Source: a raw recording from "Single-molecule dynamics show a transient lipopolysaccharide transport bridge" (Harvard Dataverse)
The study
The authors label one subunit of the machine (LptA, B, C, D or E) in bacteria (inferred to be live Escherichia coli) and film single molecules by TIRF, which lights only the cell side next to the coverslip. By general knowledge, these proteins carry LPS from inner to outer membrane.

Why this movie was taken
It is one of several tracking recordings of labelled LptB, the cytoplasmic ATPase of the inner-membrane complex, made with and without arabinose induction of LptC(G153R), a mutant with disrupted binding to LptA. This is an uninduced control; nothing is added during filming. Yellow to white: LptB (tag and exact dye unknown; the file name says "jf dye"). Blue: cell bodies from one inverted phase-contrast still taken about 25 s earlier and repeated in every frame, so it cannot show change and may be offset. First 150 of 500 frames, 0.10 s apart, 0 to 15.2 s; 30.7 µm spot-rich crop, 0.080 µm per pixel. Smoothed, background-subtracted, own contrast; no bleach or drift correction. Spots can vanish by bleaching, blinking or leaving the lit zone; some may be dye on glass.

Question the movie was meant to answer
How do single LptB molecules move in uninduced cells, for comparison with cells induced to make LptC(G153R)?

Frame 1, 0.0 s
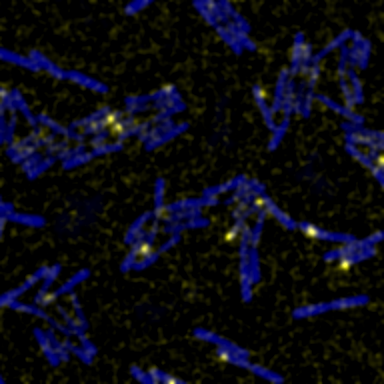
LptB powers lipopolysaccharide (LPS) export in these rod-shaped cells, presumably *E. coli*. From other work, two LptB subunits sit on the cytoplasmic face of LptF and LptG in the inner membrane, and their ATP hydrolysis drives LPS out of that membrane and onto a periplasmic bridge. LptC passes LPS to LptA, which links to LptD and LptE in the outer membrane.

LptB's motion can therefore report its partners. A complex joined to a bridge should be held nearly still, an unbridged one should wander in the inner membrane, and free cytoplasmic LptB should move too fast to form a sharp spot at 0.1 s per frame. LptC(G153R), which binds LptA poorly, should shift that balance. These uninduced cells provide the baseline.

At the start, about a dozen compact LptB spots stand out, most on or just beside cells, while many cells have none, so visible labelling is sparse. The sharp spots suit membrane-associated LptB that moved little during the exposure, though one frame cannot distinguish tethering from slow diffusion. The brightest may hold more than one dye, perhaps both LptB copies of a complex. Spots at cell edges may reflect offset from the earlier phase image, or dye on glass. Fainter haze within clustered cells could be rapidly moving or out-of-focus LptB, or autofluorescence.

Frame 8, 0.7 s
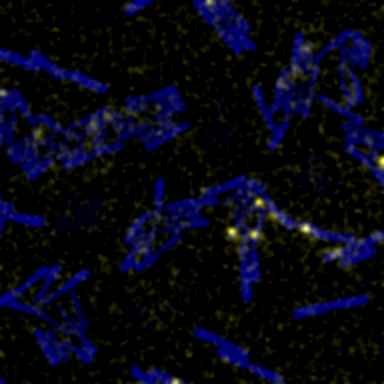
LptB already shows more than one kind of behaviour in these uninduced cells. One molecule in the central cluster and one at the edge of the right-hand cells hold their places to within about 0.05 µm throughout. That stillness suits complexes joined to a bridge, although dye stuck to glass would look the same, especially at a cell's edge. LptB at a neighbouring cell end is just as bright but flickers and shifts by up to about 0.4 µm, so it is loosely confined rather than held.

In the slender cell to the right of the cluster, the LptB spot stays put until 0.3 s, is missing at 0.4 s, then returns and creeps toward the near pole, ending about 0.5 µm from its start. This suits one blinking molecule wandering in the inner membrane, though a second one could have replaced it. The spot below the adjacent cells dims after 0.4 s as it shifts about 0.4 µm, then gives way to diffuse signal, as a molecule that starts to move would.

Several others vanish within a few frames, while a new one lights up in the downward-pointing cells beside the cluster at 0.6 s. Bleaching, blinking, faster motion and leaving or entering the lit zone cannot be separated here, so disappearance alone does not show unbinding.

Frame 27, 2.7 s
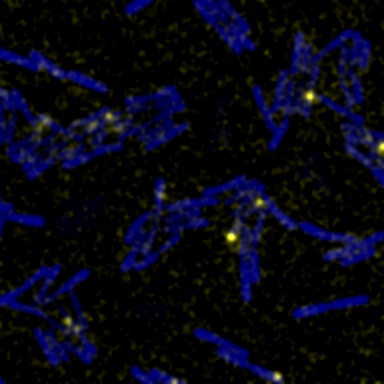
LptB shows its clearest mobile and confined behaviours side by side. In the slender cell right of the cluster, the molecule reverses its earlier creep toward the near pole and travels about 0.9 µm the other way along the cell by 1.3 s, staying sharp until it is lost by 1.6 s. That fits an unbridged complex diffusing in the inner membrane better than directed transport.

The cluster's LptB spot instead does not move by more than about 0.1 µm, as tethering predicts, though glass-bound dye remains possible. The cell-end LptB shifts about 0.5 µm at 0.8 s, is dark from 1.9 to 2.2 s and is bright again by 2.7 s within a few tenths of a micrometre of where it began. Blinking of a molecule that roams a small patch of membrane would do this, as would new arrivals at one site.

Below the right-hand cells, where LptB was lost in the first second, a bright spot lights up again at 1.4 s and stays within about 0.5 µm until 2.0 s. The molecule in the downward-pointing cells stays within about 0.4 µm until it is lost by 1.2 s. The steady spot at the edge of the right-hand group is gone by 1.1 s; the one at 2.7 s lies about 1 µm away, so its identity is uncertain.

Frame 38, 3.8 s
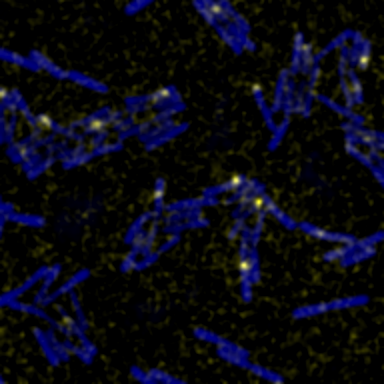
LptB's stationary and locally roaming behaviours separate more clearly here. The cluster's long-lived molecule dims and brightens but shifts by less than about 0.1 µm, as expected for a complex held by a bridge, though equally for dye on glass.

The cell-end LptB signal blurs at 2.9 s, sharpens about 0.4 µm away at 3.1 s and is back near its start by 3.3 s, then fades. If this is one molecule, glass-bound dye is unlikely: it probably diffuses within a small patch of inner membrane, perhaps limited by the pole. LptB in the upper right-hand group similarly shifts about 0.5 µm, vanishes and reappears nearby before being lost.

In the cluster's downward-pointing cells, LptB appears by 3.1 s and stays within about 0.3 µm from 3.3 s on, a candidate for tethering although less still than the cluster's molecule. In the cluster's upper cells, LptB lights up at 3.0 s and stays within about 0.4 µm before it is lost by 3.7 s. Two other spots, at a cell pole and the cluster's upper edge, become clear only at 3.8 s.

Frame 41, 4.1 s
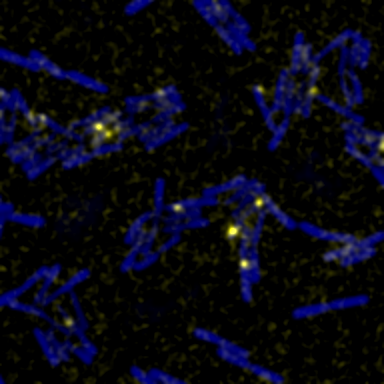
LptB still divides into confined and mobile behaviours. The central cluster's long-lived molecule holds its site, and the one in the downward-pointing cells dims at 3.9 to 4.0 s but is bright again within about 0.2 µm of its earlier position. That extends its dwell to roughly 1 s, compatible with a bridged complex that flickers.

LptB at the cell end, dark at 3.8 s, lights up again at 3.9 s within about 0.4 µm of where it faded and is very bright by 4.1 s. This is the same site that has blinked since the start, so a returning or replaced molecule is likelier than a newly formed complex. Its brightness need not mean several dyes, because clearly roaming LptB elsewhere becomes as bright.

In the upright slender cell, LptB dims at 3.9 s and is lost by 4.0 s through motion or dye loss. The spot that sharpens at 4.1 s lies about 1.8 µm away in another cell, at a place already lit at 3.0 to 3.6 s, so it is probably a different molecule. In the left-hand group, a second spot emerges at 4.0 s about 0.9 µm from the first; independent arrival or unblinking is likelier than a complex splitting.

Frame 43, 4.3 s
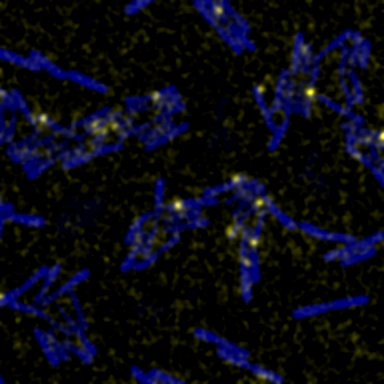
LptB continues in mixed modes, and dimming dominates this interval. The bright spot at the cell end loses much of its signal by 4.2 s and is fainter still at 4.3 s, without leaving its small patch. Blinking or a slight move out of the lit zone would explain this; loss of one of several dyes is possible but nothing here requires it.

In the downward-pointing cells, LptB holds its site through 4.2 s and is still faintly present at 4.3 s, when another spot sharpens about 1.7 µm away. Because the first has not gone, the newcomer is probably a separate molecule rather than one that jumped.

Two steady spots, in the cluster's upper cells and at its upper edge, stay within about 0.2 µm, consistent with bridged complexes or stuck dye. In the left-hand group, one of the pair lies about 0.8 µm away by 4.2 s and both then sink toward the haze; that suits membrane diffusion if identities are preserved, though crowding makes this uncertain.

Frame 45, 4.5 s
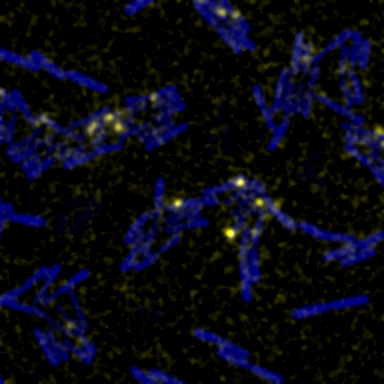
LptB shows that a dim molecule need not be a bleached one. The cell-end spot, fading at 4.3 s, brightens again at 4.4 s and is among the brightest at 4.5 s, within about 0.1 µm of its site. Such recovery is not stepwise bleaching; blinking or a brief move out of the lit zone fits better.

The two spots in the cluster's upper cells and at its upper edge now differ. The first holds its site, as a bridged complex might, while the one at the upper edge brightens and drifts about 0.4 µm along or around its cell, suggesting slow diffusion in the inner membrane.

In the upper right group, a bright LptB spot dims and broadens at 4.4 s and is gone by 4.5 s, as movement or dye loss could produce. In the left-hand group, three spots sharpen from the haze. Two lie within about 0.4 µm of where the fading pair was at 4.3 s, so they are probably the same molecules drifting apart, while the third is a separate one, newly arrived or unblinked.

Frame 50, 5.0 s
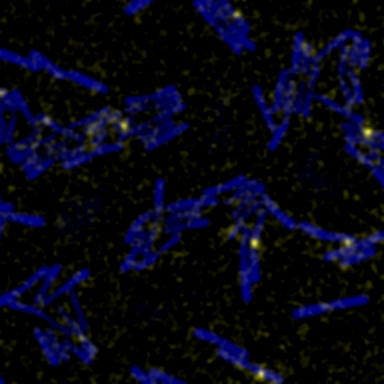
LptB's confined population thins abruptly. The central cluster's long-lived molecule, which had not moved by more than about 0.1 µm since the start, is dimmer at 4.9 s and gone in a single step by 5.0 s, as expected when one dye bleaches. The steady spot in the cluster's upper cells follows the same course. Loss without prior wandering suits bleaching or blinking better than release from a bridge. The molecule that had drifted at the cluster's upper edge is already nearly gone at 4.6 s.

The very bright LptB at the cell end shifts about 0.4 µm and stretches into two lobes by 4.8 s, then drops to haze at 4.9 s. This again argues against stuck dye there; two nearby molecules, or one moving during the exposure, would fit. LptB sharpens in the downward-pointing cells at 4.9 s, about 1.8 µm away in another cell but within about 0.1 µm of the spot seen there at 4.3 s, so a returning local molecule is likelier.

In the right-hand group, LptB travels about 0.8 µm from its 4.5 s position by 4.8 s, passing roughly halfway at 4.7 s, then slows. Apart from a gap at 4.6 s this reads as one molecule diffusing in the inner membrane.

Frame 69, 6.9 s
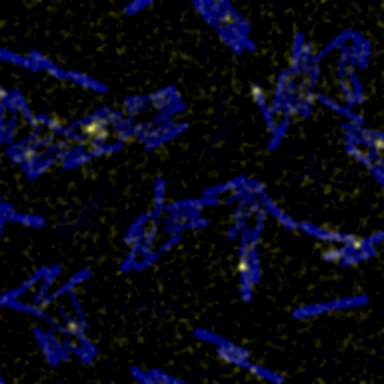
LptB changes from moving to lingering within the downward-pointing cells. The upper molecule keeps its place until 5.2 s, covers about 0.7 µm toward the cluster by 5.4 s, then stays within about 0.5 µm, flickering, until it is lost by 6.7 s. Outer-membrane proteins are held in islands while inner-membrane proteins generally diffuse freely, and an inner-membrane protein bridged to an outer-membrane one takes on its restricted motion (PMC5852019). The run is thus probably unbridged LptB in the inner membrane, and the pause could be capture or chance. Lower down, another LptB spot wanders over about 0.6 µm along its cell from 5.6 to 6.9 s, dimming at 6.4 to 6.5 s, which is too loose for stuck dye.

In the lowest cell pair, a second bright LptB spot is already present at 5.1 s beside the first, so they are separate molecules. It is dark at 5.3 to 5.4 s, returns at 5.6 s, shifts roughly 0.6 µm by 6.6 s, then fades. LptB at the pole of the V-shaped pair is present at 6.3 s, absent at 6.6 s and back near the same site at 6.9 s, which favours blinking in one place.

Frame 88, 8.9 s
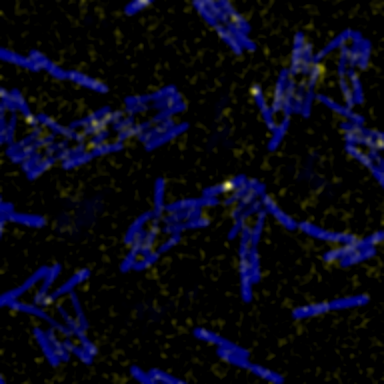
LptB returns repeatedly to the same few places, so confinement outlasts any single bright spell. At the pole of the V-shaped pair it is missing from 7.0 to 7.7 s, shows at 7.8 and 8.1 to 8.3 s, and is bright again from 8.8 s, always within about 0.4 µm of its 6.9 s position. At the cluster's upper edge it shows at 7.0 to 7.5 s, is nearly lost at 8.0 to 8.5 s, and is bright from 8.6 to 8.9 s within about 0.5 µm. Blinking molecules kept in a small membrane patch would do this; so would fresh LptB arriving there.

LptB also returns to the cell end beside the downward-pointing cells. It is bright from 7.9 to 8.1 s, shifts about 0.4 µm and then fades, close to where it blinked during the first 5 s.

LptB beside the V-shaped pair is bright at 7.2 s, creeps about 0.4 µm by 8.0 s while dimming, and is gone by 8.5 s, suggesting slow membrane diffusion. In the right-hand and lowest cell pairs, LptB stays within about 0.4 µm until 7.8 s before dimming or disappearing, and the spot low in the downward-pointing cells fades in place. None of these losses shows release.

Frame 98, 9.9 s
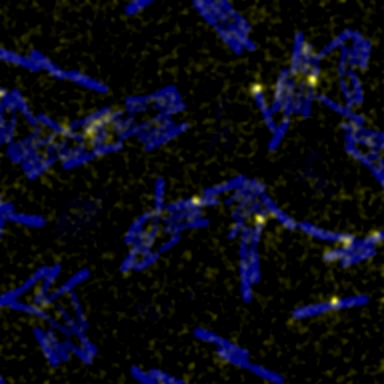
LptB at the cluster's upper edge now proves mobile. It shifts about 0.4 µm along its cell by 9.2 s, dims at 9.4 s, reappears at 9.5 s, then lies about 0.7 µm back the other way one frame later and is gone by 9.8 s. If this is one molecule, stuck dye and a rigid bridge are both unlikely; unbridged diffusion in the inner membrane fits.

Nearby LptB in the cluster lights up at 9.1 s and, apart from dimming at 9.3 to 9.4 s, stays within about 0.3 µm, a fair tethering candidate. In the isolated lower right cell, LptB remains within about 0.5 µm near mid-cell from 9.1 s, free of crowding but looser than a rigid bridge would allow. At the junction of the right-hand cells, LptB lights up at 9.4 s and stays within about 0.4 µm.

LptB at the V-shaped pair's pole vanishes at 9.6 s and is bright again by 9.8 s within about 0.3 µm, again favouring blinking in one place. In the downward-pointing cells, the spots at 9.4 and 9.9 s lie about 1.9 µm apart in different cells and are probably different molecules.

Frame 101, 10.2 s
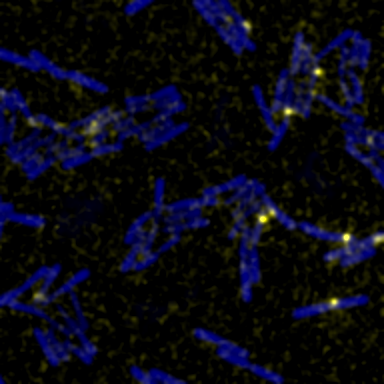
LptB again loses and gains bright molecules while several others hold position. In the isolated cell, LptB near mid-cell now moves only about 0.1 µm, so the looser wandering noted there is not continuous; 0.3 s is too short to call it bridged. At the junction of the right-hand cells, the LptB signal present since 9.4 s brightens at 10.0 s and stays within about 0.2 µm, as slowed or confined LptB could do.

In the upper right group, LptB holds its site through 10.0 s, fades at 10.1 s and is bright at 10.2 s about 0.7 µm away along the cell edge. A faint spot partway between at 10.1 s supports one unbridged molecule diffusing in the inner membrane, though replacement is possible.

LptB at the V-shaped pair's pole and in the central cluster both dim progressively and are gone by 10.2 s, the latter after shifting about 0.3 µm; neither loss shows release. In the slender cell beside the downward-pointing cells, an LptB spot appears about 0.9 µm from the persistent one, so it is a separate molecule.

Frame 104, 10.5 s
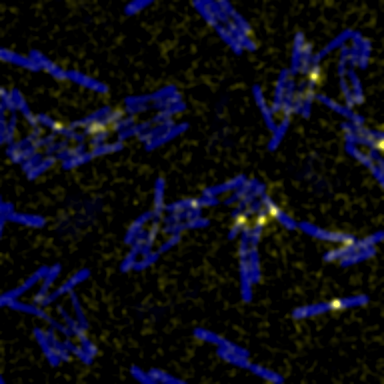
LptB molecules in and beside the downward-pointing cells keep holding separate sites, which fits confinement better than exchange between spots. The persistent one stays within about 0.3 µm. The second, about 0.9 µm away in the adjoining slender cell, sinks into haze at 10.3 s and is bright again at 10.4 and 10.5 s within about 0.2 µm of its site. Bridged complexes that blink would do this, as would stuck dye. A third LptB spot sharpens at 10.5 s in a neighbouring cell where the signal was smeared along the axis at 10.4 s, perhaps a mobile molecule slowing in the inner membrane, though a new arrival is possible.

LptB in the isolated cell likewise fades at 10.3 s and returns within about 0.2 µm, extending its quiet spell. At the right-hand junction, by contrast, LptB dims and shifts about 0.4 µm, so its confinement over the last second was loose.

In the upper right group, one LptB molecule drifts about 0.4 µm without breaks, suggesting slow diffusion, while two others vanish for reasons these frames cannot resolve.

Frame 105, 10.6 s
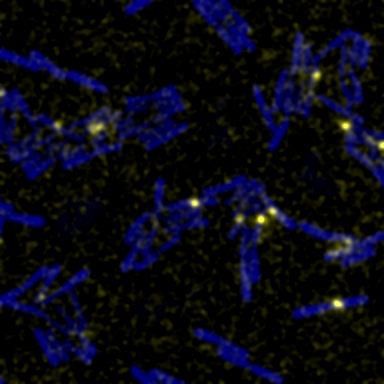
LptB mostly holds position over this single 0.1 s step, while its brightness changes more than its place. The three molecules at the base of the downward-pointing cells and the adjoining slender cell each stay within about 0.1 µm, although two dim. The one that had just sharpened there has therefore not resumed moving, which fits slowing or a new arrival, but one step cannot show tethering to a bridge. LptB in the isolated cell also stays within about 0.2 µm, prolonging its quiet spell.

At the central cluster's upper edge, LptB brightens without moving, so the faint spot at 10.5 s was probably a real molecule partly dark or out of the lit zone. At the far-right group, a bright LptB spot shows beside a cell pole, more than 2.5 µm from any bright neighbour and within about 0.3 µm of a fainter signal seen at 10.4 s. It is therefore probably one local molecule, or dye on glass, unblinking rather than a fresh arrival.

At the right-hand junction, LptB spreads into haze along the cells, which supports loose confinement and motion in the membrane, though bleaching could contribute.

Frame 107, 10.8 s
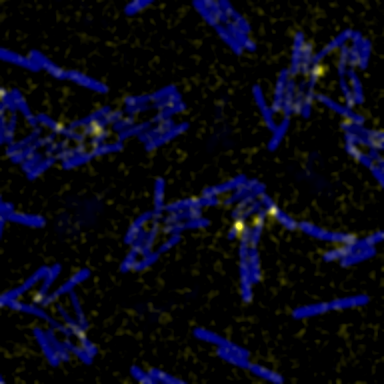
LptB at the base of the downward-pointing cells now shows mobility and confinement side by side. The molecule nearest the central cluster, probably the one that sharpened at 10.5 s, brightens as it moves about 0.6 µm along its cell in two similar steps. This makes stuck dye or a rigid bridge unlikely and supports the mobile reading, so its stillness at 10.6 s was only a pause. LptB on the opposite side stays within about 0.1 µm, as a bridged complex might, while the one between dims and shifts about 0.3 µm.

In the isolated cell, LptB dims at 10.7 s after shifting about 0.3 µm and is gone by 10.8 s, ending its quiet spell through bleaching, blinking or movement. At the cluster's upper edge and beside the far-right pole, LptB fades near its site, revealing nothing about release.

In the upper right group, LptB shifts about 0.4 µm by 10.7 s and then stays put, broadening, as loosely held or slowly diffusing LptB could.

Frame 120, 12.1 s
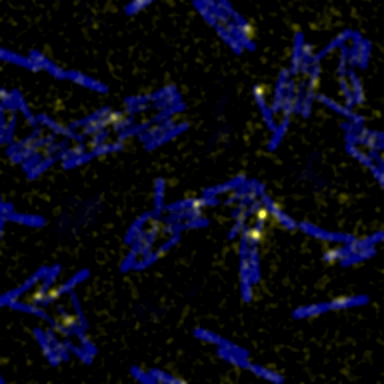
LptB's dark spells again prove temporary. In the isolated cell, LptB is bright again at 11.0 s, so its loss at 10.8 s need not have been bleaching, though a newcomer is possible. It stays within about 0.3 µm until 11.4 s, then drifts roughly 0.7 µm along the cell by 11.9 s, which weakens the case for a rigid bridge and suggests slow diffusion in the inner membrane.

In the downward-pointing cells, the left LptB molecule fades while the middle one brightens. Both are visible at 11.0 s, so this is not one molecule jumping. The middle one shifts about 0.5 µm by 11.4 s, then lingers within about 0.3 µm. Below it, another LptB creeps about 0.8 µm toward it from 11.7 to 12.1 s, as an unbridged complex could.

By contrast, one LptB in the left-hand group holds within about 0.2 µm from 11.4 to 12.1 s, compatible with bridging or stuck dye.

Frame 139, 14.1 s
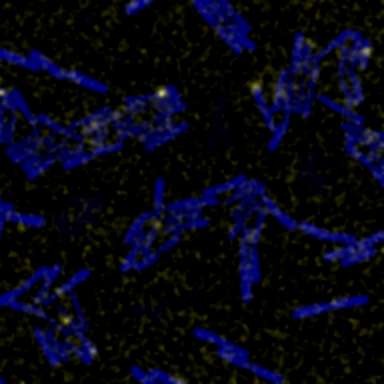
LptB's repeated returns to one place extend its longest local dwells, while molecules nearby roam. At the pole of the V-shaped pair, LptB is missing at 12.4 and 13.1 s but visible at 12.8 s and through most of 13.5 to 14.1 s, always within about 0.5 µm. Even when brightest it shifts by up to about 0.3 µm between frames, which stuck dye should not do, so a blinking, pole-confined complex or repeated arrivals fit better.

In the lower left group, one LptB drifts about 0.8 µm along its cell and most of the way back before it is lost by 13.8 s, as slow inner-membrane diffusion would allow; the loss does not show release.

In the slender cell beside the downward-pointing cells, LptB creeps about 0.7 µm toward the cluster from 12.8 to 13.5 s, then fades, consistent with unbridged diffusion. The lower spot in those cells recurs over about 0.8 µm until 13.9 s, looser than a rigid bridge should allow if it is one molecule. LptB also returns in the short cell beside them from 12.5 to 12.9 s, staying within about 0.4 µm. Their upper bright spot is gone by 12.4 s, its fate unresolved.

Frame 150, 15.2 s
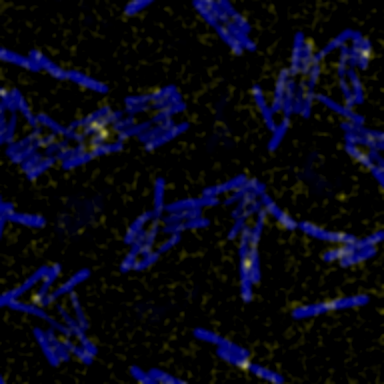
LptB again shows confinement free of crowding. In the isolated cell, a molecule near mid-cell stays within about 0.3 µm from 14.3 to 15.0 s, dims at 14.8 s without leaving its site, and is faint at 15.2 s. A bridged complex fits, though LptB drifted in this cell earlier, so this is either a slowed molecule or another one; stuck dye remains possible.

In the left-hand group, two LptB spots lie about 1.9 µm apart at 14.8 s, so they are separate molecules. One creeps about 0.7 µm by 15.2 s, suggesting unbridged diffusion in the inner membrane.

At the V-shaped pair's pole, LptB fades in place by 14.7 s, whereas LptB in the far upper-right cells disappears and returns within about 0.3 µm. Neither darkening shows release. This uninduced baseline therefore contains confined and mobile LptB, but these frames cannot give the fractions or prove bridging.

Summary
LptB is the ATPase that, in other work, drives LPS out of the inner membrane through LptF and LptG onto a periplasmic bridge of LptC, LptA and LptD. In these uninduced cells, sparse LptB molecules showed a range of motion. Very few were truly still: the central-cluster molecule moved by less than about 0.1 µm until it vanished in one step at 4.9 to 5.0 s, and one at the right-hand edge did the same to 1.0 s. More were loosely confined, wandering over 0.3 to 0.8 µm, such as those at the cell end beside the downward-pointing cells (0.0 to 4.8 s), low in those cells (5.6 to 6.9 s) and at the V-shaped pair's pole. Others travelled along cells: about 0.9 µm by 1.3 s in a slender cell, 0.7 µm from 5.2 to 5.4 s, 0.8 µm from 4.5 to 4.8 s, and 0.6 µm between 10.6 and 10.8 s. Travel suits unbridged complexes diffusing in the inner membrane. An inner-membrane protein bridged to an outer-membrane one takes on the latter's restricted motion (PMC5852019), so loose confinement could reflect bridging. Many molecules darkened and signal returned nearby, as at 4.3 to 4.5 s, so disappearance does not show complex disassembly.

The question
The movie answers partly. Uninduced LptB is mixed and mostly slow: of 52 bright tracks lasting at least six frames, only two scattered by less than 0.07 µm, and the median shift per 0.1 s was about 0.13 µm. The stillest molecules are not necessarily the bridged ones, because the central one sits at a cell edge, and in two sister recordings the longest-lived still spots lie clear of cells, as dye on glass would. Loose confinement inside cells, for example in the isolated cell from 9.6 to 10.5 s, is better evidence for held LptB but cannot prove a bridge. Blinking and crowding break tracks, and sharp, slow molecules are easiest to follow, so fractions and diffusion coefficients remain uncertain. In a rough check of the same kind, two other uninduced recordings gave 0.10 and 0.14 µm and two induced ones about 0.11 µm. These overlap, so the effect of LptC(G153R) needs full tracking of all recordings.

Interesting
1. LptB signal recurs at the V-shaped pair's pole (0.0, 4.1, 8.9 s, and intermittently to 14.5 s) and at the cell end beside the downward-pointing cells (0.0 to 4.8 s, then 7.9 to 8.1 s). It shifts by 0.1 to 0.5 µm between frames, unlike stuck dye, so a blinking complex confined at the pole or repeated arrivals are likelier. Recurrence is fairly certain, its cause is not. Mapping many tracks onto cell outlines, with dye-only controls, would test it.

2. Some LptB seems to switch between pausing and moving: in the downward-pointing cells (running from 5.2 to 5.4 s, then lingering for about 1.2 s; still at 10.6 s, about 0.6 µm away by 10.8 s) and the isolated cell (quiet, then drifting from 11.4 to 11.9 s). Bridges might form and break within seconds, but chance pauses in diffusion are possible. Confidence is low. Two-colour tracking with LptA, and the same analysis after LptC(G153R) induction, would help.

3. The left-hand group keeps spots and haze from 0.0 to 15.2 s, while some other cells show few. Uneven labelling or expression, overlapping cells, or autofluorescence could explain this. The contrast is moderately certain. Unlabelled controls and per-cell molecule counts in well-separated cells would distinguish these.

